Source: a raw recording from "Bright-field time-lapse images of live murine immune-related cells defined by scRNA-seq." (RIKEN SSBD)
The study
The depositors filmed single live mouse cells, then isolated each with an automated cell picker and profiled it by single-cell RNA sequencing, which gave its type. One set covers three cell lines (T cell, leukemia, hematopoietic progenitor), apparently imaged as a mixture (inferred from the file name); another covers primary blood mononuclear cells.

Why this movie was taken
It is one of many recordings collected to pair a cell's live appearance with its sequencing-defined type; it was not chosen for any event. This cell was assigned to the hematopoietic progenitor line. No treatment, stimulus or control is recorded; medium, temperature and substrate are unknown. Greyscale bright field, 20x objective, one focal plane, no fluorescent marker: brightness is optical contrast and depends on focus. 30 frames, 1 min apart, 0 to 29 min. The field is a 32 x 32 µm crop, enlarged 4x (0.08 µm per pixel as shown; original 0.32), with fixed contrast and no frames dropped or averaged. The crop appears re-centred on the cell in each frame (inferred), so travel across the dish cannot be read.

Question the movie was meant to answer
The record states none for this movie; a neutral one is what the cell's outline, size and internal texture look like over 29 min, and whether they change.

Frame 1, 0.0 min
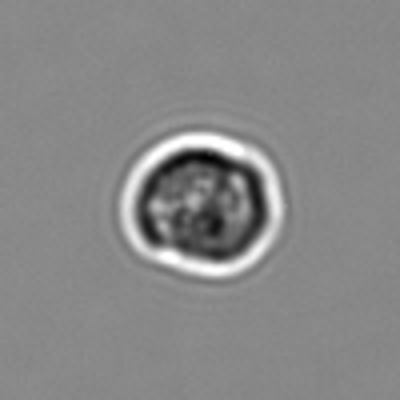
The subject is a single living mouse cell, later assigned by its RNA profile to a hematopoietic progenitor line. Progenitors of this kind generally grow as rounded, weakly adherent cells: a contractile actin-myosin cortex under the membrane, working against internal pressure, keeps them compact, while local changes in cortical tension or membrane attachment let them ruffle, bleb or become polarised. The nucleus typically fills much of the cell, leaving limited cytoplasm for mitochondria, vesicles and granules. The recording applies no known stimulus, so it follows what this cortex and interior do unprovoked over 29 minutes.

At the start the cell looks intact: it is about 10-12 µm across, with a continuous, sharply refracting edge and no blebs or long protrusions. It is not a perfect sphere, because two shallow indentations on roughly opposite sides give it a gently lobed contour. Uneven cortical tension probably explains them. An early cleavage furrow is also possible, since the cell is modestly elongated roughly across the line joining them (about 12 by 10 µm), but the dents are shallow and one frame cannot decide. The interior is heterogeneous, with bright patches and a compact dark body off-centre, presumably organelles, vesicles or nuclear structure. Focus also sets this contrast, so neither the nuclear boundary nor the dark body can be identified.

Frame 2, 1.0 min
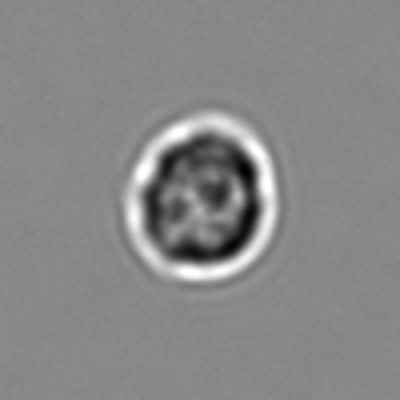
The cell has remodelled its outline within one minute, so its cortex is either mechanically active or the whole cell has turned. The two opposing indentations are gone from their earlier positions, the long axis now lies roughly across the former one, and one end bulges as a broad, low dome flanked by shallow shoulders. In other rounded blood cells, local myosin contraction pushes cytoplasm toward a softer stretch of cortex, and a reshaping this fast would fit that. A loosely attached cell rolling over would also present a new profile. The interior does not settle it: the single compact dark body has given way to two softer dark patches separated by bright material, and no simple turn in the plane of the dish brings the old pattern into line with the new one. An out-of-plane roll, internal flow or a focus shift could each explain that, so these patches cannot be matched to the earlier body.

The loss of the paired indentations weakens the cleavage-furrow idea, since a furrow would normally persist and deepen. The edge remains continuous, with no sign of rupture.

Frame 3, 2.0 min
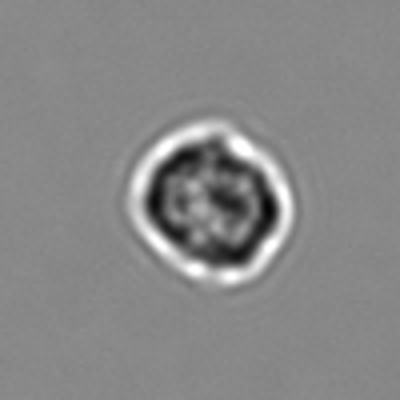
The cortex keeps remodelling while the interior roughly holds its arrangement, which favours active deformation over rolling, at least for this minute. The broad dome has shrunk to a small blunt corner with a shallow dent beside it, while the opposite side has drawn into another low corner between flatter stretches. The cell stays about as elongated as before, but its long axis has swung by some 65°. Inside, two dark patches still lie on either side of brighter material; the larger has become an oblique bar. The contents may have turned by up to about 30°, but not with the long axis, so rigid rotation alone does not explain the new outline. Some local flow, tilt or focus change remains possible.

A plausible cause is uneven myosin tension: taut stretches flatten and softer ones bulge, until actin reassembles beneath the bulge and pulls it back. In other cells, cortical actin turns over within a few tens of seconds (PMC6080608), fast enough for this. The dome's retreat within a minute argues against a stable leading edge so far, and no bleb has separated from the smooth contour.

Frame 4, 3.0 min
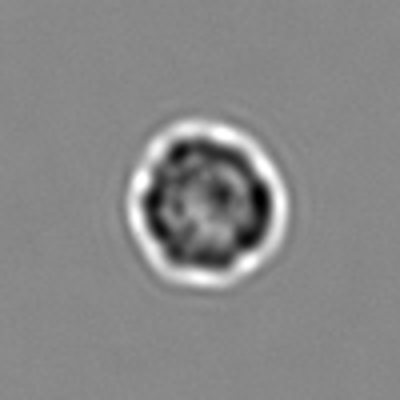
The cell rounds up as its bulges shift around the cortex, so tension is probably being redistributed rather than the cell spreading. It loses about half of its elongation in this minute, while its projected area rises by only about 5%. The blunt corner and its neighbouring dent have smoothed into a convex arc, while a shallow inward kink has appeared on the flank to one side, and the opposite end now has a flatter base between two low shoulders. Each feature so far has lasted only about a minute, which fits patches of actin and myosin assembling and relaxing locally, with no persistent front or furrow.

The interior again argues against a full roll: two dark patches remain on the same sides of the brighter material. The larger has shrunk from an oblique bar to a compact spot, partly bordered by a pale arc. That could be a nucleolus within the nucleus, but a vesicle, a small tilt or a focus shift would also explain it.

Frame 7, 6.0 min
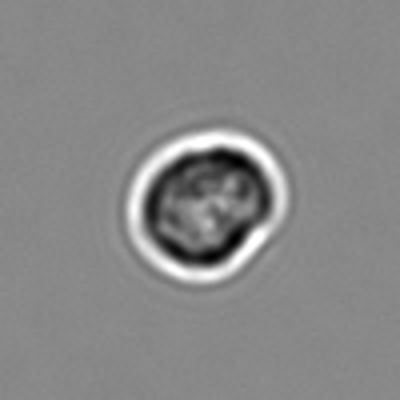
The cell rounds up and then loses its symmetry again, so its cortex probably passes through a brief spell of nearly even tension before one region departs from it. The lobes and kink smooth out by 4 min, and by 5 min the outline is almost circular at much the same diameter. When actin-myosin tension is even, internal pressure rounds a weakly attached cell this way. Within the next minute one flank flattens into a straight stretch with a slight notch at one end, leaving the cell oblique and a little elongated. Local contraction could draw that flank in, as could reduced outward support there. Mitotic rounding is unlikely, as the round shape was lost so quickly, and a one-sided flattening is not a furrow.

The interior separates these two steps. It keeps its arrangement, with at most a small turn, from 3 to 5 min, as the compact dark spot persists and then joins a broad central band, so the cell rounded in place. By 6 min the pattern cannot be matched at all. An out-of-plane roll could therefore have exposed an existing flat face, though internal flow or a focus change might also rearrange this texture.

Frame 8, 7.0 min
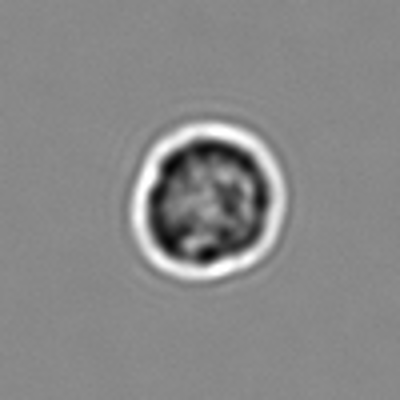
The cell has pushed its flattened flank back out within a minute, so the inward pull there was probably another brief imbalance in cortical tension. If local myosin contraction had drawn that flank in, its relaxation would let internal pressure refill it. The side is now convex apart from a shallow dent near its end, and the cell is almost as wide as it is long, at much the same size. The cortex is still not even: slight new dents mark the opposite flank, which was smooth at 6 min.

Rolling remains a real alternative, since turning the flat face out of profile would also restore a round outline. The interior cannot exclude this: a dark patch now lies to one side and a bright pocket sits near the edge beside the remaining dent, neither traceable to the previous minute. Internal flow or a focus change could do the same.

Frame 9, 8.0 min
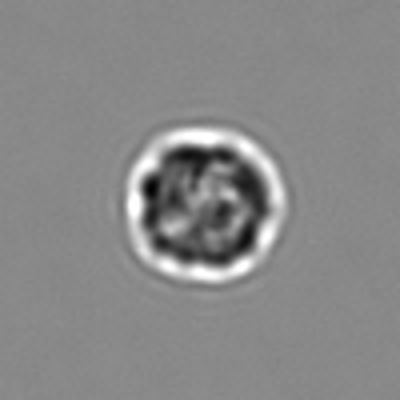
The cell's cortex has gone from a few broad dents to many small ones, so tension or membrane folding now probably varies over distances of 1-2 µm. Shallow scallops run around much of the inner margin, while the outer contour stays nearly circular and the diameter hardly changes. Fine ruffles or folds supported by actin could produce this, as could small, low bulges where the membrane is less firmly held. Clear blebs would stand out from the contour, and none do. A small focus shift could also sharpen surface relief that was already there.

Inside, a dark patch partly ringed by pale material and a bright pocket near the edge both resemble features at 7 min, each displaced in the same sense around the cell centre by roughly 30-40°. If these are the same structures, the cell or its contents turned. The marginal dents do not clearly follow, so the new scalloping probably reflects cortical remodelling as well as any rotation.

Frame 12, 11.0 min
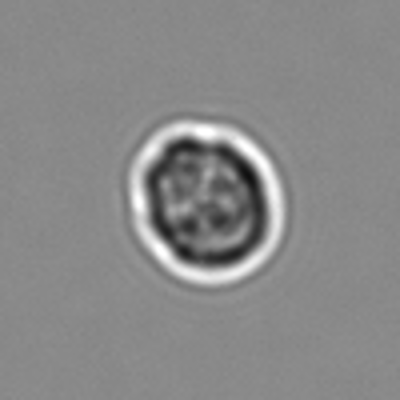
The cell's cortex returns from many small folds to a few broad deformations, so the scalloping at 8 min was another short-lived state. By 9 min most of the margin has smoothed, leaving one narrow notch with the bright edge thinned over 1-1.5 µm on either side of it, one of these stretches forming a small, faint-edged corner. A local contraction next to softer, bulging patches could produce that group. They are gone at 10 min, when the cell is a rounded triangle, and by 11 min it is an oblique oval with a shallow dent at one end. It has not clearly grown or shrunk, which fits shifting cortical tension rather than swelling.

Between 8 and 9 min a dark patch and a marginal pale pocket stay near their earlier positions, so the folds probably relaxed without the cell rolling, although the match is loose. The interior is harder to follow afterwards. A pale crescent lies along much the same side at 10 and 11 min, but the rest of the texture does not match as the triangle becomes an oval, so deformation, tilt and a partial roll all remain possible for that step. The oval has no paired furrow, and one minute of elongation does not establish polarity.

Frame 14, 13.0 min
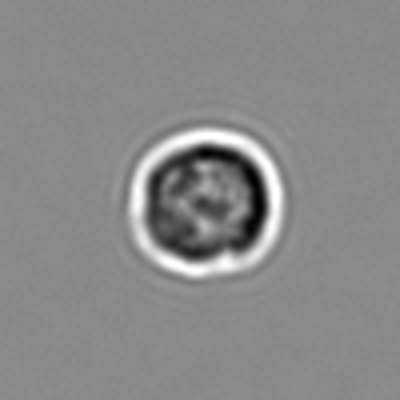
The cell gives up its oval shape over two minutes, so that elongation was a passing deformation and not the start of stable polarity. At 12 min it is a blunt, oblique lozenge, with one flank flattened and its long axis turned. The pale crescent and two dark patches stay near their earlier places, so the cortex probably reshaped around a largely stationary interior.

By 13 min the cell is nearly round, apart from one narrow notch beside a low corner, much like the pair seen at 9 min. A short strip of contracting cortex or a membrane fold could make such a notch; with no partner opposite and no elongation across it, it does not look like a cleavage furrow. This second step is less clear: the crescent is lost, a dark patch now lies centrally, and the rim is darker along one side. The cell may have tilted or rolled, though a focus change could contribute.

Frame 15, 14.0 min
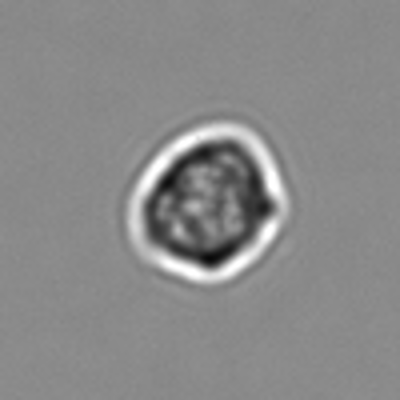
The cell leaves its nearly round state for an angular one, so its cortex is probably again divided into taut, straightened stretches with softer points between them. The notch has filled out into a straight flank, and the low corner beside it may have sharpened into the blunt vertex now close to the same place. A second, smaller corner projects about 1 µm from the neighbouring side, where the bright edge is thinner and dimmer and a dark spot lies just inside. Cytoplasm pushing into a weakly supported patch of cortex could produce this, as could a small actin-based protrusion or a membrane fold. It has no neck or rounded cap, so I would not call it a bleb.

Overall size changes little, which again points to redistributed tension. The central dark patch has given way to finer mottling that cannot be matched to 13 min, so the cell may also have turned or its focal level shifted.

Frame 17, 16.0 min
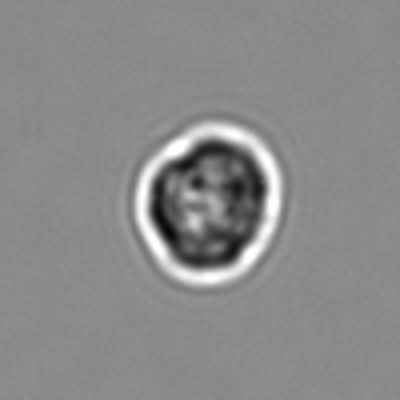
The cell makes another faint-edged corner and loses it within two minutes, so weakly supported patches of cortex probably keep appearing and being repaired. By 15 min the side corner and lower vertex of 14 min have smoothed out, the cell is an oblique oval about a quarter longer than wide, and a new dim corner, flanked by a shallow notch, sits at one end about 70° around the margin. It holds pale, mottled material where the earlier corner held a dark spot. The interior pattern and most of the outline stay in place meanwhile, so a new site is likelier than one corner carried round by rotation. A small bulge reinforced by fresh actin fits, though a thin fold or ruffle would too.

At 16 min that corner is gone and the oval is rounder and turned by about 20°, with a clear dent on one flank and a weaker one roughly opposite. The pair lies obliquely, about midway between the ends and the waist, which fits a furrow poorly. The interior no longer matches 15 min in place, and two dark spots cannot be traced back, so rolling or refocusing is possible for this second step.

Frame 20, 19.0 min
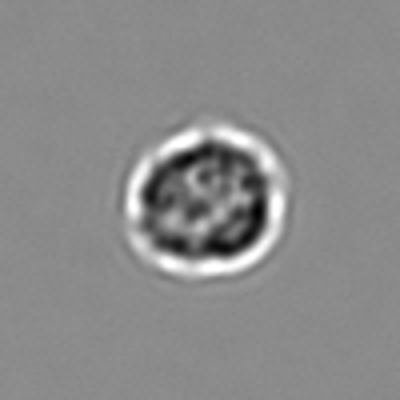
The cell goes from a few broad deformations to several weak points around its margin at once, so its cortex is probably being remodelled at many sites in parallel. By 17 min both dents have filled out, leaving one flattened flank with a low corner at its end. At 18 min that flank stays flat while the rest turns angular, with a blunt, dim corner at one end. By 19 min this corner has withdrawn and the long axis has swung by about 50°, though the cell is no more or less elongated than before. Its bright edge is interrupted in four or five places, with faint material just beyond it at two.

Small bulges where the membrane is loosely held, or thin actin-supported ruffles, could give these gaps; none has a clear bleb's neck or rounded cap. A dark spot beside the flattened flank at 17 and 18 min, and a pale oblique strip near it at 18 and 19 min, stay roughly in place while the outline turns around them. That favours deformation over a full roll, although refocusing could accentuate the gaps.

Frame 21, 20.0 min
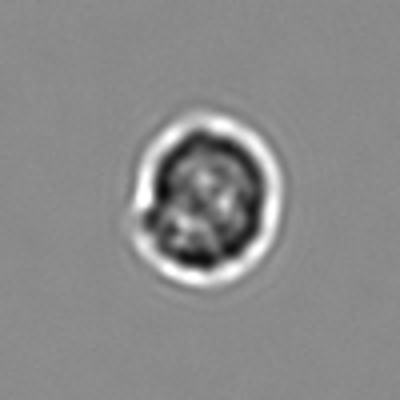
The cell's cortex seems to repair most of its weak points within a minute while one of them opens further, so support is probably failing locally and not around the whole margin. Of the several gaps at 19 min, a thinned stretch at one end of the cell remains, and the gap on one flank has become a sharper break about 2 µm wide. A dark body sits in it and faint material lies just outside. Cytoplasm pushing out where membrane is loosely held to the cortex could produce this, as could a thin ruffle or a vesicle at the edge. It has no clear rounded cap, so a bleb is possible but unproven, and nothing suggests rupture or leakage.

The cell is also slightly more elongated, and its long axis has turned by some 55°, without a clear change in size. The break lies on its side, not at an end, so it does not look like a leading edge. The pale strip seen at 18 and 19 min can no longer be traced and the interior matches only weakly, so partial rotation or refocusing remains possible.

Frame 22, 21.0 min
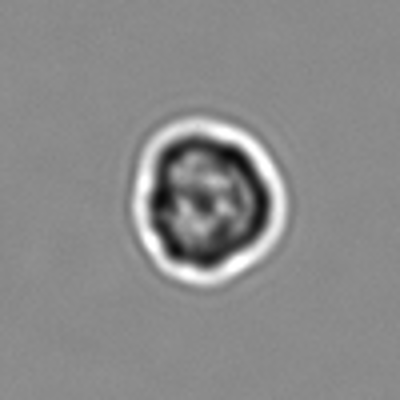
The cell closes the break in its flank within a minute, so the weak patch was probably resealed by new cortex. The bright edge is now continuous there, and both the dark body in the gap and the faint material outside it are gone. In other cells, actin reassembles under a bulge and myosin then pulls it in, usually within a minute or two. This gap, visible at 19 and 20 min, fits that timing, but a ruffle folding back would look similar. No detached particle lies nearby, so shedding of a vesicle is not supported.

The rest of the cortex shifts too: the cell shortens and widens slightly at a similar projected area, and the flank opposite the old break becomes a blunt bulge between two flatter stretches. A central dark spot and the pale patch beside it stay close to their 20 min positions, which favours repair and deformation in place over a roll, although the spot's sharper contrast may reflect focus.

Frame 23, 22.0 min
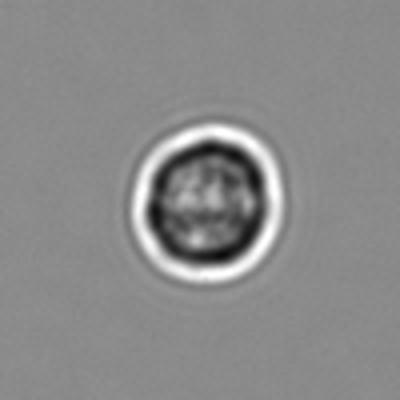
The cell rounds up and smooths its surface within a minute, so tension around its cortex has probably become nearly even, as it did around 5 min. The blunt bulge and the flatter stretches beside it have merged into a continuous arc, and most of the scalloping along the inner margin is gone. Only a low corner with a flattened stretch beside it remains at one end. The resealed flank stays closed, which supports repair there. The projected area is perhaps slightly smaller; a cell that rounds by growing taller would show this without losing volume, but the difference is close to measurement error.

The interior does not stay in place this time: the central dark spot has given way to a diffuse dark band across the cell, with pale patches on one side and a compact bright spot on the other. Rolling could therefore have presented a rounder profile, and a focus shift could also make the edge look more even.

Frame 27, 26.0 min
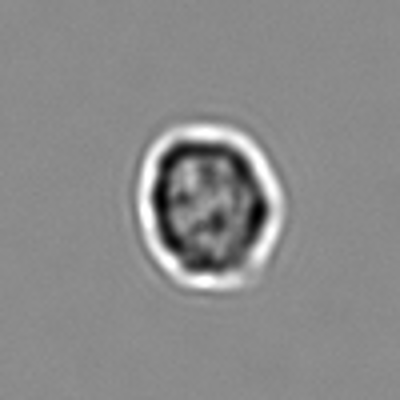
The cell stays nearly round for only about a minute more, then its cortex becomes patchy again and the weak points reappear. At 23 min it is still almost round, with faint angles. By 24 min two blunt corners stand out between straighter stretches, and by 25 min those have given way to a flattened flank with a dimmer, thinned edge at both ends. At 26 min both thin stretches are bright again. The cell is now a slightly narrowed oval, and a new gap of roughly 1.5-2 µm has opened at a corner of one end, with faint material in it. Cytoplasm bulging under loosely held membrane or a thin ruffle could produce this; no clear bleb cap is visible.

A dark patch, which shrinks to a compact spot, stays in much the same quadrant from 23 to 26 min, and pale material lies beside it at 24 and 25 min. The whole interior holds its arrangement well from 23 to 24 min and again from 25 to 26 min, so the gap probably arose at a new site and was not carried there by rolling. The match is weaker from 22 to 23 and from 24 to 25 min, where some turning, flow or refocusing is likelier.

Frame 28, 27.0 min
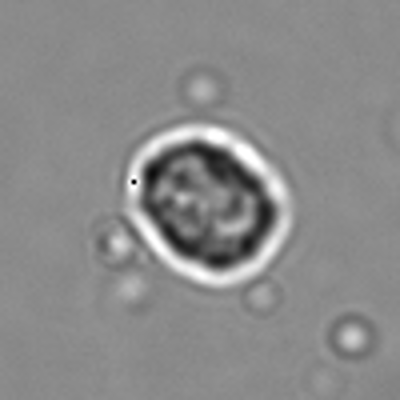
The cell now sits among at least six small round bodies that were absent a minute ago, so either its surroundings changed or it was carried to a new spot, which the re-centred crop would hide. Their appearance all around it, up to about 10 µm from its edge and at differing focus, favours suspended debris or vesicles. The cell could have shed them, but none has a neck joining it to the cell, no clear blebs preceded them, and its size shows no loss, though bodies this small would cost little volume.

The cell also appears to have turned in the plane of the dish by about 40°. Its long axis and its interior pattern, including three dark spots seen at 26 min, are displaced by similar angles in the same sense. That fits a loosely attached cell swung round by a local flow or displacement, and makes a tracking switch to another cell unlikely. After such a turn the earlier gap should lie near one end of the oval, where the edge is dim in places but unbroken, so it has at least partly closed. The edge is also thinner at a corner beside one of the bodies. A new pale crescent suggests some tilt or refocusing as well. The sharp black dot on the saturated rim is probably pixel overflow, not a membrane pore.

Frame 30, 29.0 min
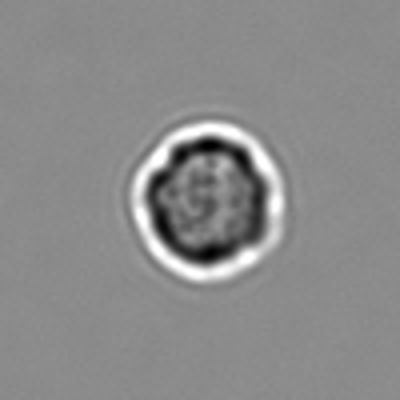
The cell indents one flank and recovers by the next minute, so its cortex is probably still alternating between local contraction and relaxation as the recording ends. The flank that was straight at 27 min has a clear dent at 28 min, beside a rounded, thin-edged lobe, with a weaker inward step roughly opposite. The pair recalls a furrow, but both are lost as the cell rounds up by 29 min, leaving shallow scallops and one thin-edged corner.

A bright spot and a pale patch stay in place from 27 to 28 min, as does the rest of the interior, which favours deformation of the same cell over a roll or tracking switch for that step. All the surrounding bodies vanish together meanwhile, so drifting debris, or displacement past it, is likelier than attached fragments.

The final step is less certain: the interior becomes finely mottled and cannot be matched to 28 min, and the profile shortens by about 1 µm while widening slightly, with a projected area some 7% smaller. Rolling, rounding taller or refocusing could explain this. Neither division, stable polarity nor rupture is seen over the 29 minutes.

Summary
A rounded, weakly attached progenitor is generally held in shape by its actin-myosin cortex, which resists internal pressure. Here the outline changed almost every minute while the cell stayed about 10-13 µm across, so tension was probably being redistributed, without sustained swelling or spreading. Two opposing indentations at 0 min were gone by 1 min. The cell became nearly round at 4-5, 8, 13, 22-23 and 29 min, and between these states it was oval, angular or flattened on one flank, as at 6, 14 and 15 min. Fine scallops ringed it at 8 min and mostly smoothed by 9 min.

Local thinning or gaps in the bright edge came and went: one flank gap was present at 19 min, sharpened at 20 min and closed by 21 min. This fits membrane bulging over weak cortex and then being resealed, but ruffles, rolling or refocusing could contribute. The cell or its contents also turned by about 40° between 7 and 8 min, and the whole cell probably did so between 26 and 27 min. Neither division, lasting polarity nor rupture was seen.

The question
The movie answers it partly. Outline: clearly yes, it changes, from lobed (0 min) to flattened on one side (6 min), angular (14 min), irregularly rounded (21 min) and nearly round with scallops (29 min), with no lasting direction of change. Size: the mean projected diameter stays between about 11.1 and 11.8 µm with no trend. The small differences follow the brightness of the refracting edge, so cell height or focus may set them; one focal plane cannot give volume. Internal texture: its appearance changes, from coarse patches with a compact dark body at 0 min to fine mottling at 29 min, but rotation, flow and focus cannot be fully separated, so real reorganisation is unproven. Deformation without a full roll is best supported at 1-5, 14-15, 17-19, 23-24, 25-26 and 27-28 min, when the interior kept its arrangement with at most a modest turn. At 0-1, 5-7, 12-13, 16-17 and 28-29 min no such match is found, so rolling or refocusing is likelier there.

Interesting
1. Weak edge patches opened at several sites and most closed within one or two minutes (9-10, 14-16, 19-21, 25-27 min). They could be small blebs being repaired; in other cells blebs expand for 10-30 s and retract over 1-2 min (PMC4632591). Confidence is moderate that they are transient, low that they are blebs. Membrane and F-actin markers imaged every few seconds would show whether membrane detaches before actin returns; ruffles should contain actin from the start.

2. Near-round states recurred without a regular interval. Cortical tension may alternate between even and patchy. Confidence is low, because rolling can also present a rounder profile: another progenitor from the same plate carries an attached body and a tail that swing together by tens of degrees per minute, so loose cells here can turn. Fast 3D imaging of a myosin reporter, with and without a myosin or ROCK inhibitor, would test this.

3. Small round bodies surrounded the cell only at 27 min, in the same minute that it turned by about 40°. They are probably debris passing or being passed in a local flow or displacement; shed vesicles are less likely. Confidence is moderate. Uncropped frames would show whether the cell moved, and a membrane label would identify cell-derived vesicles.

